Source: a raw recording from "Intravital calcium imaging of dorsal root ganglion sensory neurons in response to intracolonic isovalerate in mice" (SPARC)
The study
The authors image the exposed L6 dorsal root ganglion of live, isoflurane-anaesthetised NaV1.8-GCaMP6s mice of both sexes, and give isovalerate (200 μM) into the colon through a rectal catheter. A separate group receives alosetron, a 5-HT3 receptor antagonist, 10 minutes before isovalerate, to test for serotonergic signalling.

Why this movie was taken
It is one of many recordings collected to compare sensory neuron activity at baseline and after isovalerate, with and without alosetron. This mouse is in the group without alosetron. Grey is GCaMP6s in NaV1.8 neurons, brighter when calcium rises. Single-panel confocal view, 512 by 512 pixels, 1.66 µm per pixel; 430 frames from 0 to about 436 s, about one per second. The spine was held in a stereotactic frame, but movement is not corrected. Frames are lightly smoothed, with gamma 0.7 and one contrast for the whole movie, so brightness cannot be compared between movies. When the enema is given, and which protocol step this file covers, is not recorded. The recording was not chosen for what it shows and may be uneventful.

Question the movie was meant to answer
Does the calcium signal of neurons in the ganglion change during the recording, and if so in which cells, when and for how long?

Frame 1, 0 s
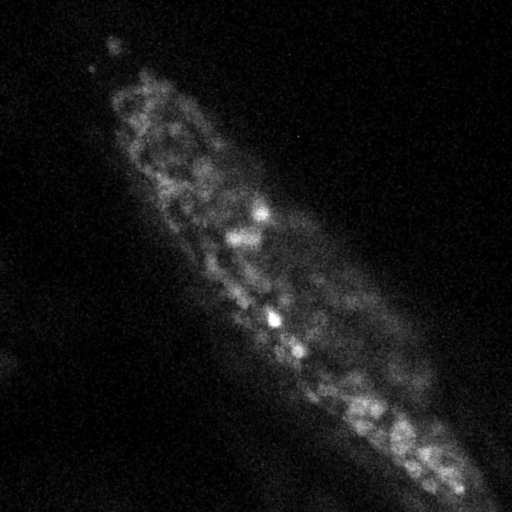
The L6 dorsal root ganglion holds the cell bodies of sensory neurons, each sending one axon branch to peripheral tissue and another to the spinal cord. Here the NaV1.8 neurons, mostly nociceptors and including many visceral afferents, carry GCaMP6s. When spikes reach a soma, voltage-gated channels admit calcium and the reporter brightens, then decays over seconds. L6 also serves skin, muscle and other pelvic organs, so probably only a minority of these cells innervate the colon.

Isovalerate is a bacterial branched-chain fatty acid. In other work it makes gut enterochromaffin cells release serotonin, which excites nearby afferent endings through 5-HT3 receptors. This mouse received no alosetron, so that route is unblocked, but whether isovalerate is present during this file is unknown.

At this moment most labelled neurons show dim, baseline-like fluorescence, packed as small rounded somata along one flank and in a cluster at one end of the ganglion. A handful in the middle stand out, the brightest along that flank. They may be firing, hold high resting calcium, express more GCaMP6s or simply lie in better focus; only change over time can tell. Dark gaps between somata probably hold unlabelled neurons, axons or vessels.

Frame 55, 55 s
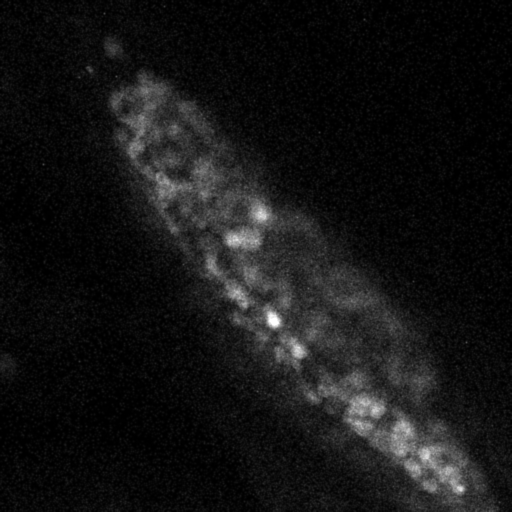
Most of the ganglion stays quiet over this first minute, but one neuron already fires in repeated bursts. The small soma just beyond the brightest cell, toward the densely packed end, starts bright and fades by about 9 s, as it would after a burst that began before the recording. It then flares within about 3 s to well above its starting level at 20 s, clears over the next 8 s or so, and flares again, less strongly, at 44 and 55 s. Rapid rises with slower decays in one soma among steady neighbours fit spike-driven calcium entry better than focus shifts with breathing. Because its level keeps changing, I call it the fluctuating neuron.

The brightest flank neuron and the bright mid-ganglion group show no discrete transients. High GCaMP6s content, raised resting calcium or steady tonic firing could each hold them up; the mid-ganglion group dims gradually, as bleaching or slowly falling calcium would produce.

Three other somata brighten weakly, one after another: one just before the packed cluster at 42 s, one on the mid-ganglion side of the brightest neuron at 47 s, and one on the flank at the far end at 51 s. No group rises together, so there is no sign yet of a recruited visceral response, whether or not isovalerate is present.

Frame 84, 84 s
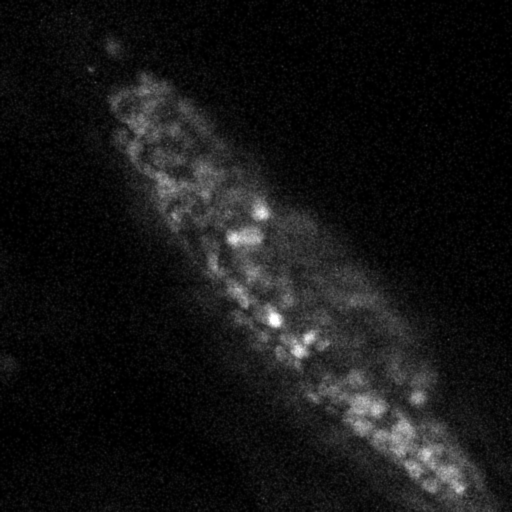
Several separate neurons fire together at the end of this interval, the first sign of shared recruitment. At 81–84 s a small soma beside the fluctuating neuron lights up from almost nothing, with a fainter neighbour next to it. Within the same 2–3 s so do the fluctuating neuron itself, a soma on the opposite flank near the packed end, a soma on the near flank about 300 µm away toward the other end, and one inside the packed cluster. Most other neurons stay steady, which argues for spike-driven calcium entry rather than a shift in focus.

Before this, activity is scattered. The fluctuating neuron fires a weaker burst at 66 s, about 10 s after the one that was under way at 55 s, so its small repeated bursts continue. The soma on the mid-ganglion side of the brightest neuron rises briefly at 63 s. The soma just before the packed cluster, active at 42 s, fires again at 78–79 s and is already fading when the group fires.

Cells several hundred micrometres apart rising together suggest a common peripheral stimulus, perhaps colonic or from movement. The adjacent ones could also be coupled through satellite glia, whose gap-junction coupling increases in inflamed ganglia (PMC4602093). Nothing here identifies isovalerate as the cause.

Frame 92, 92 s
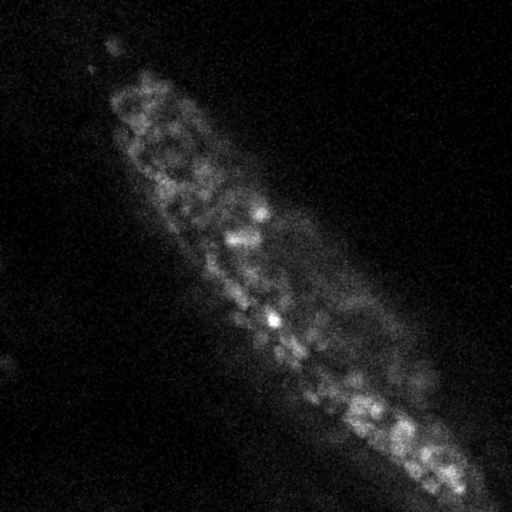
The neurons that fired together now fall silent, and each clears its calcium within seconds. The small soma beside the fluctuating neuron loses about half its rise within some 2 s of 84 s and is back at baseline by 92 s; the soma on the opposite flank, roughly 200 µm away, is nearly there by 88 s, as is the one on the near flank. This smooth decline fits calcium being pumped out of the soma and GCaMP6s releasing it after a short burst of spikes. The brightest neuron and mid-ganglion group hold steady meanwhile, so a focus shift is an unlikely explanation.

The fluctuating neuron declines over the same seconds, which supports its having shared the burst. The faint neighbour also decays, reaching near background by 87 s, but then fires a second small burst on its own at 90 s. It can therefore be driven separately from the adjacent soma, which argues against tight coupling between the two.

No new neurons are recruited. Such a brief, shared event looks more like a passing stimulus, perhaps a gut contraction or body movement, than sustained chemical drive, though a short volley evoked by serotonin cannot be excluded.

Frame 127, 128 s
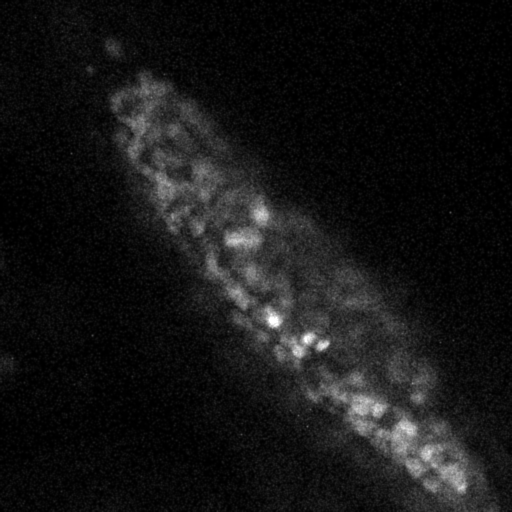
The group fires again about 44 s after its first burst, and this time recruitment is wider. Between 123 and 128 s about a dozen somata spread over some 700 µm of the ganglion brighten within a few seconds of each other. They include the two adjacent small somata beside the fluctuating neuron, the soma on the opposite flank, the one on the near flank and the packed-cluster soma from the first event. Others join: one just before the packed cluster, more within it, and at least two toward the far end. The faint neighbour I first saw at 84 s now responds strongly. The fluctuating neuron rises late, from about 127 s, after its neighbours.

Recurrence of nearly the same set, with more cells than chance overlap would give, suggests a shared input that recurs, perhaps a colonic contraction or another movement; coupling could help link the adjacent cells but not the distant ones. Isovalerate remains possible but unproven.

In between, cells fire alone: a packed-cluster neuron at 96 s, the fluctuating neuron strongly at 101 s and weakly at 116 s, and the soma on the mid-ganglion side of the brightest neuron at 117 s. The far-end flank neuron fires its first strong burst, bright at 111–114 s and clear by about 120 s. Most of the ganglion stays steady, with no sustained response.

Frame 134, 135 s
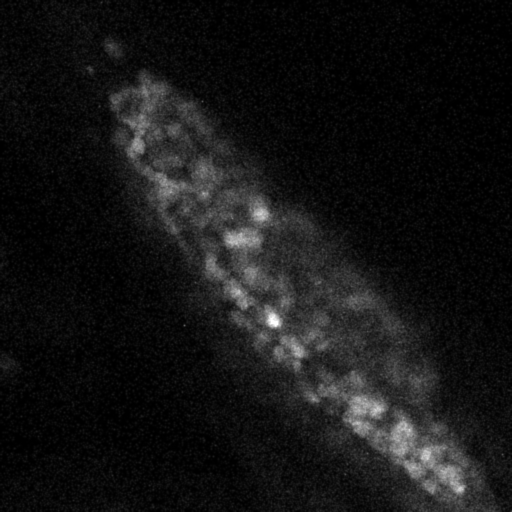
The second shared burst ends, and each responding neuron clears its calcium on its own schedule. Of the two adjacent small somata, the one nearer the brightest cell fades first, losing about half of its signal by 130 s. Its partner stays bright until about 130 s, then dims to near background by 134–135 s. The fluctuating neuron, last to rise, peaks at 129 s and declines from 130 s. The soma on the opposite flank also fades.

A focus shift should dim neighbours together, so this staggering strengthens the case for real spike bursts. It also fits a shared trigger with separate firing in each cell better than tight coupling, although differences in calcium clearance could contribute.

As the group falls silent, the flank neuron at the far end, opposite the packed cluster, begins to brighten at 135 s. It did not visibly take part in the shared burst, but it fired alone at 112 s, so this is probably the start of another burst of its own. The brightest neuron and mid-ganglion group persist; no sustained, ganglion-wide response follows.

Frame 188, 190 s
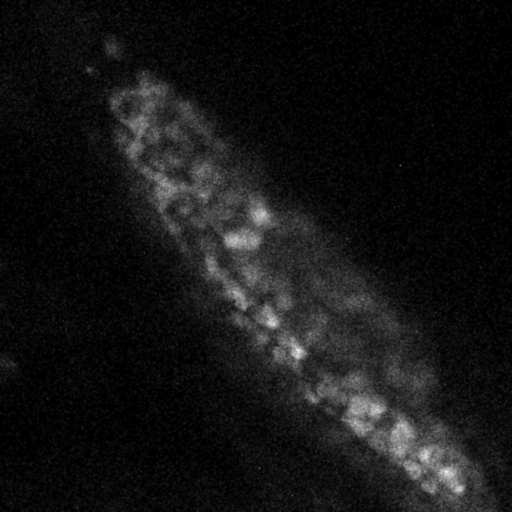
The far-end flank neuron, opposite the packed cluster, becomes the most active cell so far. The rise that began at 135 s is strong by 137 s and lasts until about 152 s, with peaks at 140 and 147 s. A second episode begins at 162 s, stays up until 169 s and clears by about 181 s. Its neighbours stay nearly steady, so at least three spike bursts are more likely than a focus shift.

The fluctuating neuron fires at 144 and 164–165 s, more weakly at 177 s, and is rising again at 190 s. Two of these bursts overlap the far-end cell's episodes, the second starting within about 2 s of them, but the later ones come as the far-end cell quietens or while it is silent. Two cells this active will overlap often, so a shared input is not established.

The soma just before the packed cluster fires at 162 s, its third burst after those at 42 and 79 s, and the soma on the mid-ganglion side of the long-bright neuron at 174 s.

The long-bright flank neuron, until now near the top of the display range, loses brightness gradually from about 150 s and steeply between 173 and 187 s. Its neighbours do not dim, so slowing of tonic firing is a better explanation than focus, and high GCaMP6s content alone cannot account for its brightness. Activity stays sparse rather than ganglion-wide.

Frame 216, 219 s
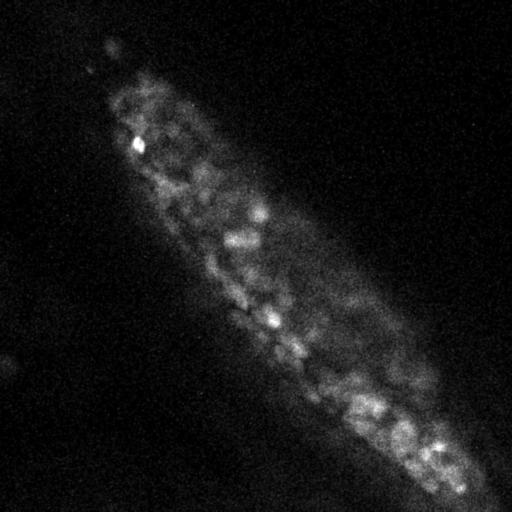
The far-end flank neuron now begins its strongest and longest response so far. It is the same soma that fired at 112, 136–152 and 162–169 s. It rises from near baseline within about 2 s at 196–198 s and stays bright through 219 s, while neighbours barely change. Its level keeps dipping and recovering, which fits repeated spike bursts better than slow clearance of one. This suits sustained chemical or mechanical drive, or intrinsic bursting, but a single cell cannot identify isovalerate.

Other cells fire alongside it. A second small flank neuron, about 100 µm toward mid-ganglion, fires one strong burst: it rises within a second at 208 s, is half faded by 213 s and almost gone by 219 s. Two neighbouring packed-cluster somata fire at 210–213 s, and one of them again, more strongly, at 219 s. These cells differ in timing and duration, so they need not share one volley.

The fluctuating neuron fires at 191–192 and 209 s. The long-bright neuron recovers by 197 s, falls to about half by 210–213 s and returns by 219 s. Somata next to both stay steady, so these swings are probably changes in firing rather than in focus.

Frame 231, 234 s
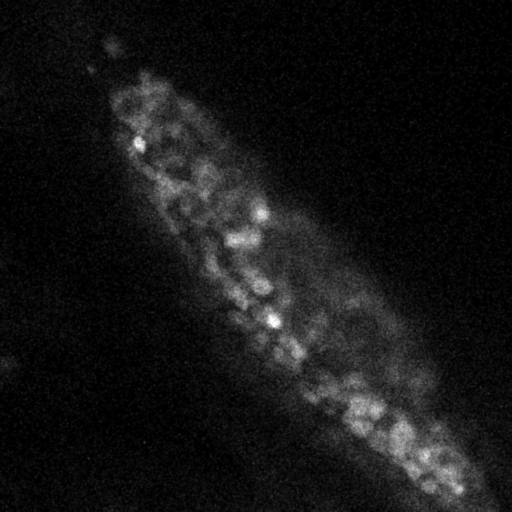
Two flank neurons on either side of the long-bright cell now fire one after the other. The fluctuating neuron is at its usual level until 224 s, flares sharply at 226 s, is fading by 229 s and is near baseline by 232–233 s. This is the profile of a short spike burst, and it comes about 17 s after the last one. Its small neighbours from the shared bursts do not join in, so its drive can be separate from theirs.

As it fades, the soma on the mid-ganglion side of the long-bright neuron rises at 230 s, peaks at 232–233 s and is still bright at 234 s, its largest response yet. Its earlier, weaker transients came at 63, 117 and 174 s, so it has been firing at nearly even intervals of 54–58 s. Such a slow, regular beat suggests intrinsic bursting or a rhythmically active target organ rather than random input.

The far-end neuron has now been bright for about 37 s, dipping to a lower level around 230 s and partly recovering, so its firing may be uneven. The packed-cluster soma that fired at 219 s clears its calcium by about 224 s, ending a brief response. Activity remains sparse, and its cause unidentified.

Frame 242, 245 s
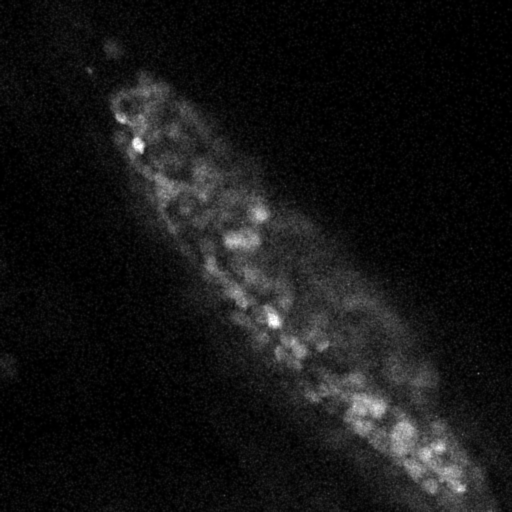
A second small neuron now fires at the end opposite the packed cluster, about 45 µm from the persistently active cell. Its soma sits at baseline through 241 s, is bright by 242–243 s and has weakened by 245 s, while nearby outlines barely change. Such an abrupt rise in a cell silent until now fits a short spike burst better than a focus shift.

The persistently active neuron dips at about 235 s, is very bright again at 238 s and dips once more by 244 s. After more than 45 s, renewed spike bursts are likelier than slow clearance alone. The two neighbours could share a peripheral input, but their very different onsets argue against tight coupling.

The soma on the mid-ganglion side of the long-bright neuron has largely cleared its calcium by 238 s, ending a brief response. The long-bright neuron itself is nearly back at its early level through this interval. At 245 s one of the small early burst partners beside the fluctuating neuron brightens. The packed-cluster soma that fired at 213 and 219 s is active again from 241 s. Recruitment remains sparse and staggered, with no ganglion-wide response.

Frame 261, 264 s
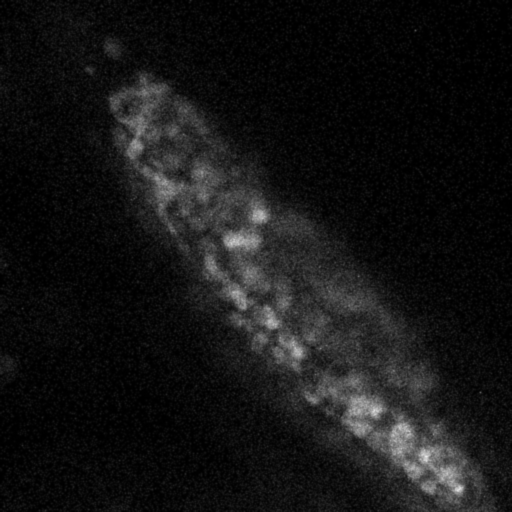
The persistently active neuron, at the end opposite the packed cluster, finally falls quiet. Its soma brightens once more at 246 s, is weaker at 251 s and close to its resting level by about 259 s, ending a response of roughly 55–60 s. The smooth final decline suggests that spiking ceased and calcium clearance caught up, which weakens the idea of impaired clearance. Its small neighbour fires a second short burst at 247–250 s and also fades by 254 s. Their shared ending could mean a common input waned, though the onsets differed.

As these cells quieten, the fluctuating neuron fires twice in quick succession: it sits at its usual level at 248 s, is very bright at 250 s, begins to fade, and is driven up again at 254 s. The second burst starts before the calcium of the first has cleared, so it is still above its usual level at 261 s. It has now burst about every 15–25 s for the past two minutes.

The early burst partner beside it, seen at 245 s, is back near baseline by 249 s, and the packed-cluster soma fades by 250 s; both were brief responses. The long-bright neuron drops steeply from 247 s to about half its earlier level by 254 s, while its neighbours hold steady, so its firing has probably slowed again. By 264 s the ganglion is mostly quiet.

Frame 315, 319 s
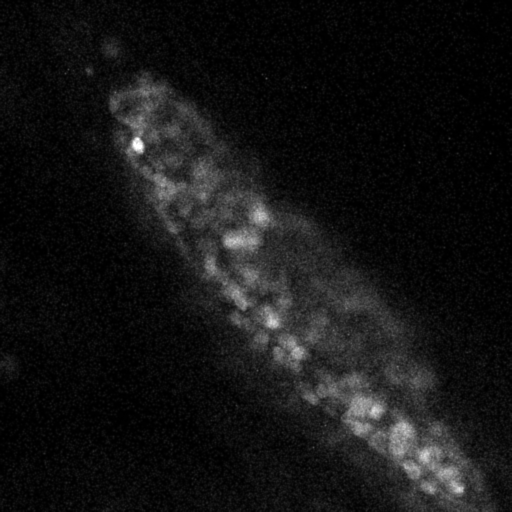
The far-end flank neuron, opposite the packed cluster, starts firing strongly again, so the quiet at 264 s was only a pause. It is at its resting level through 284 s, very bright at 286–292 s, nearly cleared by 303–305 s, then bright again from 306–307 s and still so at 319 s. It is the same soma that fired for nearly a minute before; its small neighbour stays silent. Neighbouring outlines barely change, which supports at least two episodes of spike-driven calcium entry.

The fluctuating neuron keeps its own pace, with strong bursts at 269, 292 and 311 s. The first falls while the far-end neuron, about 430 µm away, is silent; the other two start some 4–6 s after the far-end cell does. Their overlap is therefore not evidence of a common spike volley.

The long-bright neuron brightens alone at 281–284 s and has subsided by 289 s. That selective rise makes spiking likelier than focus. The soma on its mid-ganglion side fires weakly at 286 s, 53 s after its last burst, keeping its slow rhythm. The soma just before the packed cluster fires at 288–289 s, and a packed-cluster neuron at 303 s. Recruitment stays sparse, and its cause, isovalerate included, remains unidentified.

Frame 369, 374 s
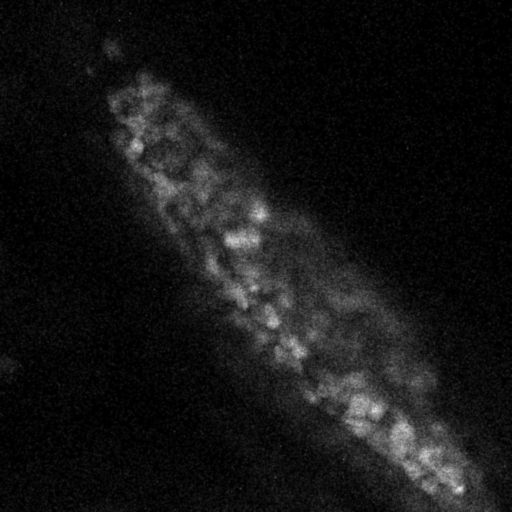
Two separate neurons keep firing in repeated episodes, but their overlap does not show a common input. The far-end flank neuron, opposite the packed cluster, stays active to about 335 s, falls to near rest at 341 s, and is bright again from 346 s, with dips near 353 and 359 s and a last peak at 363 s, before clearing by 374 s. The fluctuating neuron bursts at 329, 347 and 361 s, the last being its strongest and staying high to about 365 s, and returns to its usual level in between.

Each of these flares falls while the far-end neuron is also active, but that cell is active for most of the interval, so overlap is expected by chance. The fluctuating neuron's spacing, 14–18 s here and close to 20 s on average since about 120 s, could come from an intrinsic bursting rhythm or a rhythmic pelvic organ. It is much slower than the roughly 15 cycles per minute of pacemaker cells in mouse colon (PMC7806270).

The soma on the mid-ganglion side of the long-bright cell fires at 344 s, 58 s after its last burst. A soma close to it fires at 321–322 s, and the long-bright cell rises briefly at 322 s and weakly near 360 s. From 369 s a spot under 10 µm across brightens there, too small for most somata and so perhaps a process. Recruitment remains sparse, and isovalerate's role unknown.

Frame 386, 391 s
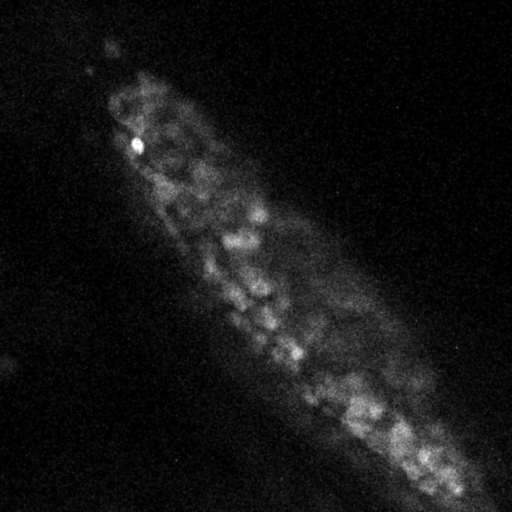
The two recurrently active neurons fire again, and this time their order reverses. The far-end neuron fires a short burst alone, bright at 375–378 s and largely cleared by 384 s. The fluctuating neuron then fires first: it rises at 385 s while the far-end cell is still dim, peaks at 386 s and is back near two-thirds of that by 391 s. The far-end cell flares at 388 s and remains very bright.

A lead of about 3 s is far too long for a shared spike volley, and the solo burst shows that either cell can be driven separately. A shared slow stimulus reaching different endings at different times remains possible, but independent rhythms explain the changing order more simply. The fluctuating neuron's interval has stretched to about 25 s, so its rhythm is loose, and the far-end cell's last two onsets are only about 13 s apart.

Neighbouring neurons stay nearly steady, favouring spiking over focus. The soma between the long-bright cell and the mid-ganglion group begins to brighten at 390 s, about 48 s after its previous onset, as its slow rhythm would predict. The tiny spot beside it, bright since about 370 s, has faded by 387 s. There is no wider recruitment that would point to isovalerate.

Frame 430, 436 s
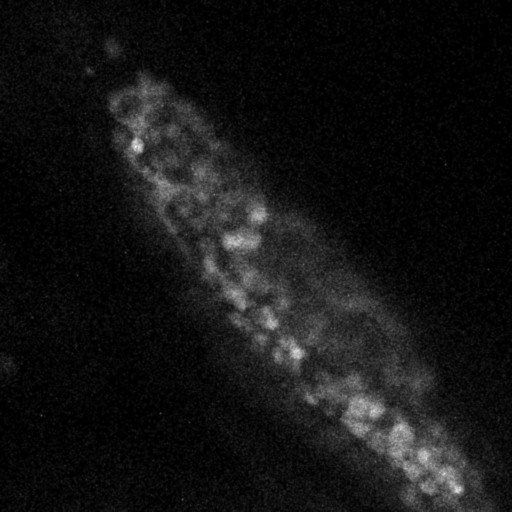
The two recurrently active neurons keep firing to the end of the recording, without a fixed relation to each other. The far-end neuron stays very bright through 408 s, is close to its resting level at 414–416 s, fires again at 417–425 s, fades by 432 s and is moderately bright again at 434–436 s. The fluctuating neuron bursts at 404–407 s, more weakly at 417 s, and as strongly as ever at 430 s, when the far-end cell is nearly quiet. Separate endings or intrinsic bursting fit this better than a shared trigger.

The soma between the long-bright cell and the mid-ganglion group peaks at 393 s and is back at baseline by 399 s while its neighbours hold steady, completing another brief response of its slow series. One packed-cluster neuron also brightens at 430 s. The long-bright neuron stays at about half its early brightness.

Overall, calcium changes in a minority of neurons, mostly as brief bursts, with the far-end cell going from weak firing at 51 s and one burst at 112 s to nearly continuous episodes. That could reflect delayed chemical drive, but without the enema time, isovalerate cannot be separated from spontaneous or mechanically evoked firing.

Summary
NaV1.8 sensory neurons carry spikes from peripheral endings toward the spinal cord. Spikes that invade the soma open calcium channels, GCaMP6s brightens, and the signal falls as calcium is cleared. Most labelled neurons kept a steady baseline throughout, while roughly 35 showed at least one calcium transient, usually a brief one.

Activity took three forms. First, a spatially scattered group fired together twice: about six somata at 81–84 s and about a dozen, including those six, at 123–129 s, spread over some 700 µm and clearing within seconds. Second, a few neurons fired repeatedly on their own. The fluctuating neuron burst from the first minute to the end, about every 20 s and loosely, and the soma on the mid-ganglion side of the long-bright neuron fired every 49–58 s from 63 s on. The far-end neuron, opposite the packed cluster, fired weakly at 51 s and strongly at 112, 136–152 and 162–169 s, for nearly a minute from 197 s, and in repeated episodes from 285 s to the end. Third, the long-bright neuron stayed high until about 170 s, then fell and recovered twice before settling at about half its early level after 254 s. The far-end and fluctuating neurons overlapped no more than chance would give. Probably each follows its own ending or intrinsic rhythm. No ganglion-wide response appeared.

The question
Yes, calcium changes, but only in a minority of cells. The two small somata are bright at 128 s and absent at 0 and 219 s. The far-end neuron is at baseline at 0 and 128 s, very bright at 219 and 319 s, and moderately bright at 436 s; its episodes last from a few seconds to nearly a minute. The fluctuating neuron's bursts rise in 2–3 s and fade over about 10 s, at 0 s (already fading), 20, 83, 101, 129 s and so on to 430 s. Nearby somata stay level during these changes and during those of the long-bright neuron, so focus does not explain them.

The movie therefore answers which cells, when and for how long fairly well, though weak events may be missed. Whether isovalerate caused any of it cannot be answered without the enema time. Repeated bursting also occurs in a mouse of the alosetron group from the same dataset, so it need not depend on 5-HT3 signalling, although the protocol step of that file is unknown too.

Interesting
1. The far-end neuron moves from weak firing to prolonged, repeated firing. This could mean sensitised or chemically driven endings, or intrinsic bursting. I am confident of the activity, not of the cause. Retrograde tracing from the colon, a logged enema time, vehicle and alosetron would test chemical drive; blocking the peripheral nerve, as lidocaine does for spontaneous firing in inflamed mice (PMC11017743), would show whether firing starts in the ganglion.

2. A scattered group fires together at 84 and 128 s, more cells at 128 s than chance overlap would give, with no equal event afterwards. This could reflect a passing contraction or movement reaching many endings, with glial coupling plausible only for the adjacent pair, about 28 µm apart. I am confident of the co-firing at 128 s. Simultaneous colonic pressure recording and a gap-junction blocker such as carbenoxolone would separate these.

3. Two neighbouring flank neurons beat at different tempos, about 20 s and about 55 s, the slower one with remarkably even intervals. Intrinsic bursting or rhythmic organs could each explain this. I am confident of the intervals, not of the source. Colonic and bladder pressure recorded with the calcium signal would test the second.

4. The long-bright neuron is clearly dimmer at 319 and 436 s than at 0 s, after falling and recovering while its neighbours held steady. Tonic firing that slows and stops fits best, and bleaching cannot produce the recoveries; it may add to the slow dimming seen also in the mid-ganglion group. My confidence is moderate. A calcium-insensitive second fluorophore and local lidocaine would help.

